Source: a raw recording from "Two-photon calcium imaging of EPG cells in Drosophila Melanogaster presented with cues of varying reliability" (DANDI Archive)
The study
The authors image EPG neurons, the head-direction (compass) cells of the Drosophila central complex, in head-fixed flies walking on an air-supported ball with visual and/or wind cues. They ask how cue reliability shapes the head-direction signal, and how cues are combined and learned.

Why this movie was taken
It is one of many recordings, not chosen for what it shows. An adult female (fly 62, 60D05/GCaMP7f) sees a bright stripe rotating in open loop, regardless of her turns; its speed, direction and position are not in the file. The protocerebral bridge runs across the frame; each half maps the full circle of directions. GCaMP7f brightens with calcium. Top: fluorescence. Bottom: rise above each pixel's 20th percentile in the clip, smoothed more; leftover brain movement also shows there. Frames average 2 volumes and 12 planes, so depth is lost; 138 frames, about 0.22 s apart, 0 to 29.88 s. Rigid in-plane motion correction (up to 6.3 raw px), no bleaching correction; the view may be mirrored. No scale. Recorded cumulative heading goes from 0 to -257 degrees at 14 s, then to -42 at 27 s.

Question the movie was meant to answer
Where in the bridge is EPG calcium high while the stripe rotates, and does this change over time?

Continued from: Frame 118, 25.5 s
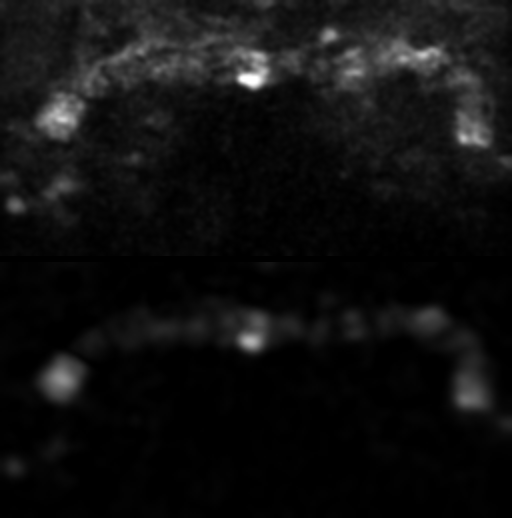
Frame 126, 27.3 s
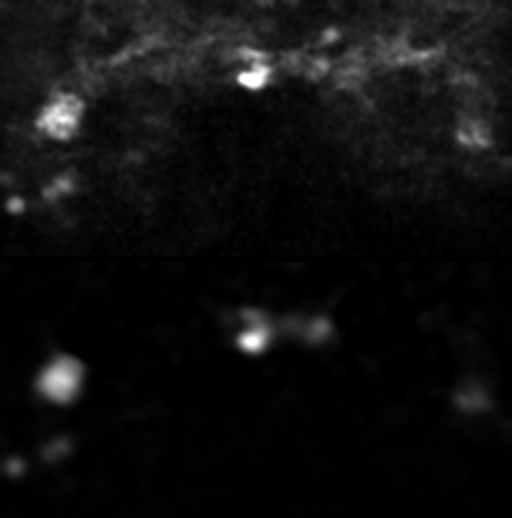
The compass completes the crossing begun at 25.5 s, as one sharp bump replaces weak activity spread across most of the bridge. Until 26.6 s the handover is slow: the midline EPG signal gains, the second half's lateral end rises unevenly, and the first half's lateral end holds while its middle glomerulus lingers faintly. Between 26.6 and 27.0 s the first half's lateral end loses most of its calcium, and its middle glomerulus and the second half's diffuse activity fall to near baseline. At the leading edge, an inner glomerulus of the first half brightens through 27.3 s.

Probably recurrent excitation strengthened the new peak until Delta7 and ring inhibition cleared the rest. The abrupt clearing may include a depth shift, but that poorly explains simultaneous gains at the peak and leading edge. Cell bodies below the active lateral end brighten too, as around 11 s, supporting somatic EPG calcium.

The bump thus regains its 10–15 s position, but from the other side: it first reached that heading moving backward from its early advance, and now arrives moving forward. Reaching one heading from both sides could reflect a preferred or strongly anchored direction, though two visits cannot show that.

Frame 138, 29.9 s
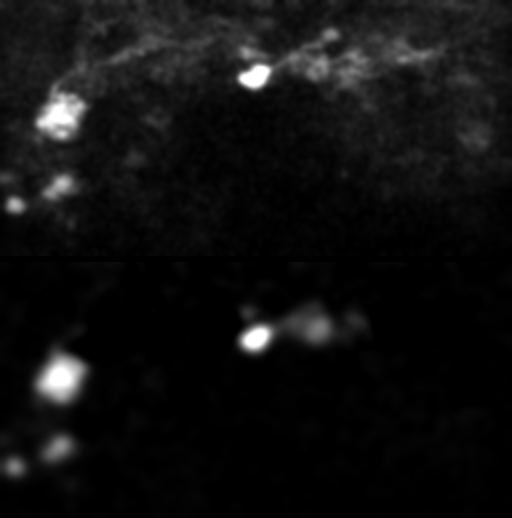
The compass settles on the regained heading and sharpens around it rather than moving on. EPG calcium in the second half's lateral end climbs to its strongest level since 27.3 s, while the midline glomerulus brightens until much of it saturates the display. Behind the bump, the first half's lateral end drains slowly to near baseline by 29.9 s, and the second half's most medial activity persists before dimming over the last half-second. Probably recurrent excitation reinforces the core while Delta7 and ring inhibition finish clearing the trailing flank.

Ahead of the core, the first half's inner EPGs remain weakly active, and the next glomerulus outward joins faintly from about 28.6 s, then weakens by 29.9 s. The second half shows no clear matching recruit, so this is at most a weak probe, not a step.

Cell bodies below the active lateral end brighten alongside it, again suggesting somatic EPG calcium. Thin neurites stand out more at the end, so a depth shift may contribute to the final changes. With the stripe's path unknown, this stability cannot show whether vision or self-motion holds the bump.

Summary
EPG neurons hold the fly's heading as one bump of activity on a ring, copied into each half of the bridge. Local excitation probably sustains the bump, shared inhibition suppresses other headings, and turning or visual input moves it.

The bump started compact (0 s), then advanced and broadened in fits and starts until 4.1 s, by about one and a half glomeruli. It partly reversed, lost its preference at 6.3 s and re-formed by 8.1 s, displaced backward past its starting point. It reached past the map's wrap point at 9.6 s, slipped back and mostly held until 15.3 s, probing forward in pulses, then stepped forward. A competing peak appeared at 15.9 s, nearly opposite on the ring, and won by 18.8 s. The bump slid backward by 20.9 s, stepped further at 23.6 s, reversed by 24.4 s and crossed the wrap point forward, opposite to its crossing at 9–10 s. By 27.3 s it had regained its 10–15 s position, where it sharpened until 29.9 s.

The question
EPG calcium is usually high in matching groups of neighbouring glomeruli in both halves, and their location clearly changes. At 0 s the active groups are inner-to-middle in the first half and outer-to-middle in the second. At 4.1 s both have shifted the same way. At 15.0 s calcium is high in the second half's lateral end, at the midline and in the first half's inner glomeruli. At 20.9 s it lies in the second half's middle and medial glomeruli and the first's outer ones. By 29.9 s the 15.0 s pattern has largely returned. The movie answers where and when clearly, but cannot show whether the bump tracks the stripe, whose path is missing.

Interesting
1. The bump does not follow recorded turning. From 0 to 15 s the bump ended only about one to one and a half glomeruli from its start, while the fly turned a net 218 degrees (257 at 14 s). Second by second, bump and turning velocities were essentially uncorrelated (r about -0.1). In another fly under the same kind of stripe, the bump travelled more than one and a half turns, nearly all one way; here it went back and forth. Conflicting stripe and self-motion input may cause this. Low confidence: heading is sampled once a second and the stripe is unknown. Test by regressing bump velocity on stripe and turning velocities, and by repeating in darkness.

2. Jump between headings (15.9–18.8 s). Two peaks coexisted before one won, with little activity between them, suggesting competition through inhibition. Moderate confidence, since both halves agree. Test with faster ellipsoid-body imaging, stripe jumps and Delta7 silencing.

3. Shape varies with heading. The bump was bright and sharp at 15.0 and 29.9 s, the same heading reached from opposite sides, but broad at 4.1 and 20.9 s. That could reflect stronger anchoring at one heading, or uneven expression and depth. Low confidence. Test with repeated stripe rotations, a calcium-insensitive reference label and depth-resolved volumes.

